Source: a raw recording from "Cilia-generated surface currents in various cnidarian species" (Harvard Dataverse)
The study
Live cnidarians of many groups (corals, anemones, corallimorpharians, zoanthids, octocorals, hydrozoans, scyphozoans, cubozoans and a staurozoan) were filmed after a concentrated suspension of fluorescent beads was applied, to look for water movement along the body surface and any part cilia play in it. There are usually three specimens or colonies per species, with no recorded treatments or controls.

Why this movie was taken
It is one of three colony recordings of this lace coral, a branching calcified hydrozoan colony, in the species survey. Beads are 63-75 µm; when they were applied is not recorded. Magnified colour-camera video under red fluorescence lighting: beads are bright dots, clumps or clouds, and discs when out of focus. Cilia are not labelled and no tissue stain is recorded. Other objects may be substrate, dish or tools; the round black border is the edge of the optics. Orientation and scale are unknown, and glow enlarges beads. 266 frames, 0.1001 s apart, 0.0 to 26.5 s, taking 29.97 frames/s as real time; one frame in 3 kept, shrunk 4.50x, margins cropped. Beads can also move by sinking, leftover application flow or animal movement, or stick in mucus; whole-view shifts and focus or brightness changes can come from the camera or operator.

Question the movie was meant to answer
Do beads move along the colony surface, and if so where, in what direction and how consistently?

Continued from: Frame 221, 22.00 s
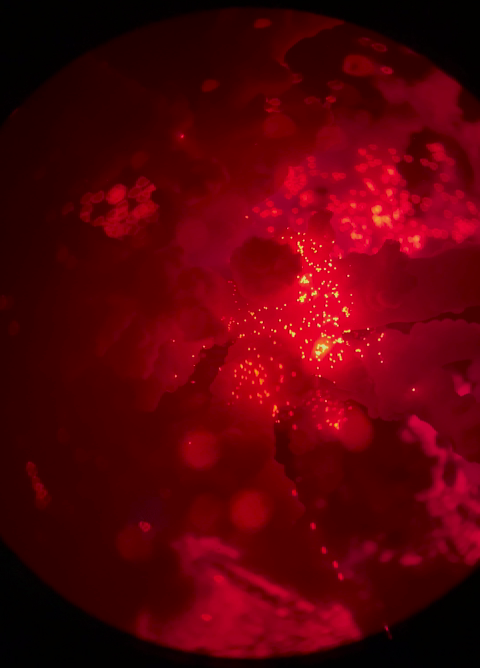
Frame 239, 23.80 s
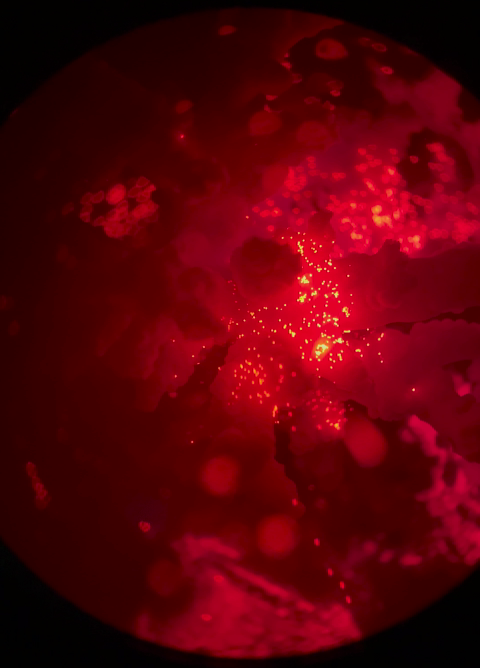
The water over the colony keeps turning past its top and flank, and its speed now looks organised around the central branches. Above the upper clumps, two bodies nearest the branches travel about half as far as those on the outer margin. On the flank, the body leaving the knob beside the densest load covers about half the distance of those following it, and the outermost goes farthest. Slow motion near the middle and faster motion outside, on opposite sides, fits dish flow slowed by the skeleton better than water driven along the branches by cilia, though height above the colony could add to the difference.

The central tissue still holds its beads. The isolated sharp bead below the stream is uncovered again as the blurred body passes on, having shifted less than its own width, so it was not swept along. The file of lumps keeps shearing, its far end moving more than twice as fast as the branch end. No polyp visibly responds.

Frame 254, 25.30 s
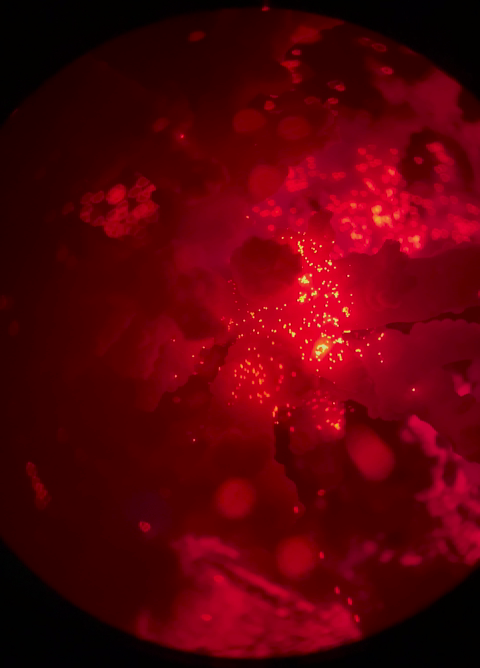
The water around the colony keeps bending past the top of the branches and down one flank, while the central tissue holds its sharp beads in the same arrangement. Speed still rises away from the branches: the bodies above the upper clumps cover only about half to two-thirds the distance of those at the outer margin, and the body beyond the knob beside the densest load about half that of the two following it.

That slow body and the file of lumps both head away from the colony, and no bodies visibly return on the far side. I was therefore too firm about one broad circulation: a curved stream is visible, a closed eddy is not. Dish flow still fits better than cilia.

The isolated sharp bead creeps about its own width or less, and its path now bends toward the upper branches, well off the line of the bodies passing above. It is therefore not simply dragged by that stream; slow flow close to the surface, rolling or weak local transport remain. The file keeps shearing, and a new lump appears beside its branch end, probably emerging from behind the skeleton. No polyp visibly responds.

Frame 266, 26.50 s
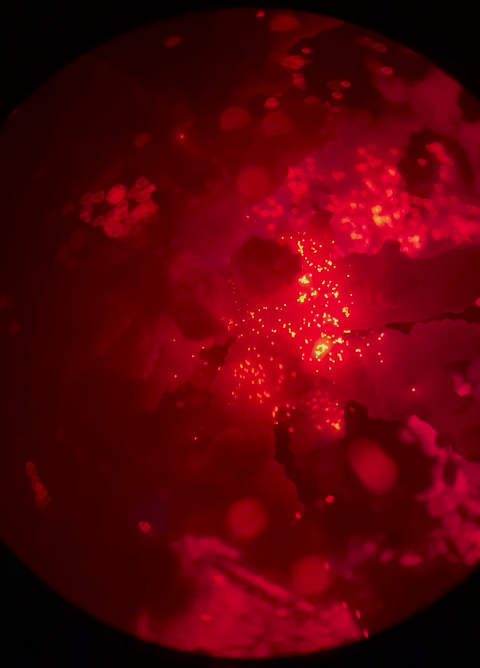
The water off the branches is still flowing in a curve past the top of the colony and down its flank, while the central tissue keeps its sharp beads in the same arrangement. Bodies above the upper clumps cover about half to two-thirds the distance of those at the outer margin, and the body beyond the knob beside the densest load covers a little over half that of the two following it. The file of lumps still shears, its far end moving nearly three times as fast as its branch end. The isolated sharp bead shifts less than its own width.

Beads therefore do travel around this colony, steadily and along repeatable paths, but mostly in water above or beside it. The central branches show no shared direction. On the arm toward the gap, about half the beads still edge outward by a small fraction of their width and none detectably go back, so a very slow local creep along the surface is present. Its cause is open: beads could be rolling or settling, or cilia could be moving beads weighed down or held by mucus. Dish flow remains the likeliest driver of the faster stream, and no polyp visibly responded.

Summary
*Stylaster roseus* is a colony of tiny connected polyps on a branching skeleton, and it depends on moving water for food, oxygen and waste removal. At 0.00 s beads lie fresh on the central branches beside a tool, probably the applicator, which withdraws at 0.10 s. From about 0.6 to 4.5 s the loose load slumps, spreads and leaves the focal plane, probably through sinking and leftover flow; about two in five central beads shift more than their own width in each of the first two intervals. The rest of the movie is a slowing: central beads fall from roughly half a bead width per second to a few hundredths by the end, and some gather into small knots. From the first second to the end, blurred beads or clumps stream above the colony, curving past its top and down one flank. They enter at about ten bead-glow widths per second early on and about nine late, so the stream hardly fades, but each slows to about half or less near the branches. A file of beads shears across a gap. Countable sharp beads fall from about 340 at 3 s to 210 at the end, so "unchanged" in my notes holds only over short intervals. The retained beads are probably held by mucus or weight. I saw no extended polyp, capture or response.

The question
This movie answers it partly. Beads clearly move around the colony, and the overlying stream is consistent in direction (10.80, 17.20 and 26.50 s). Along the surface the picture is mixed. On the central branches about half the beads followed from 5.7 to 26 s move more than a bead width, but with no shared direction. On the arm toward the gap, 10 of 16 followed beads shift outward and none back, by about one bead width on average, against the stream above; beads on the neighbouring knob mostly shift the same way (11 of 18). An isolated sharp bead creeps steadily toward the colony centre, and the larger upper clump spreads outward. These are local, slow patterns, not a colony-wide current. For scale, ciliary flow close to black-coral tissue averages about 0.3 mm/s (PMC13319206), four to five of these bead diameters per second, far faster than the arm's creep. The overlying stream is at least that fast and is strongest away from the branches, which fits dish flow better than cilia. Its persistence argues against a short application pulse, and its driver is unseen. Surface beads also slow with time in the other two colony recordings, as settling would predict. With heavy beads and no control, weak cilia or mucus-slowed transport cannot be excluded.

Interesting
First, the isolated bead creeps about ten of its own glow widths over 26.5 s at a nearly constant pace, and near the end its path bends well off the line of the stream above. I first called it partly stuck; a steady pace fits slow near-surface flow, rolling, or local ciliary or mucus transport better. Confidence is low as to which. Filming a settled bead in still water, with and without a cilia inhibitor, would test this.

Second, beads on the arm and knob creep outward and the larger upper clump keeps spreading while its inner part stays (3.10 to 26.50 s). This could be gravity moving beads off rounded surfaces, branch-edge flow peeling off loose ones, or surface clearing toward the edge. Confidence is moderate that the creep is real, low for any cause. Focal stacks and smaller, neutrally buoyant beads would separate depth from transport.

Third, central tissue retains many beads beneath a moving stream, some gathered into knots. Mucus may trap particles as a feeding or cleaning step. Confidence is moderate for retention, low for mucus. Mucus staining, longer filming and dead-skeleton controls would help, with food extract to test polyp responses.

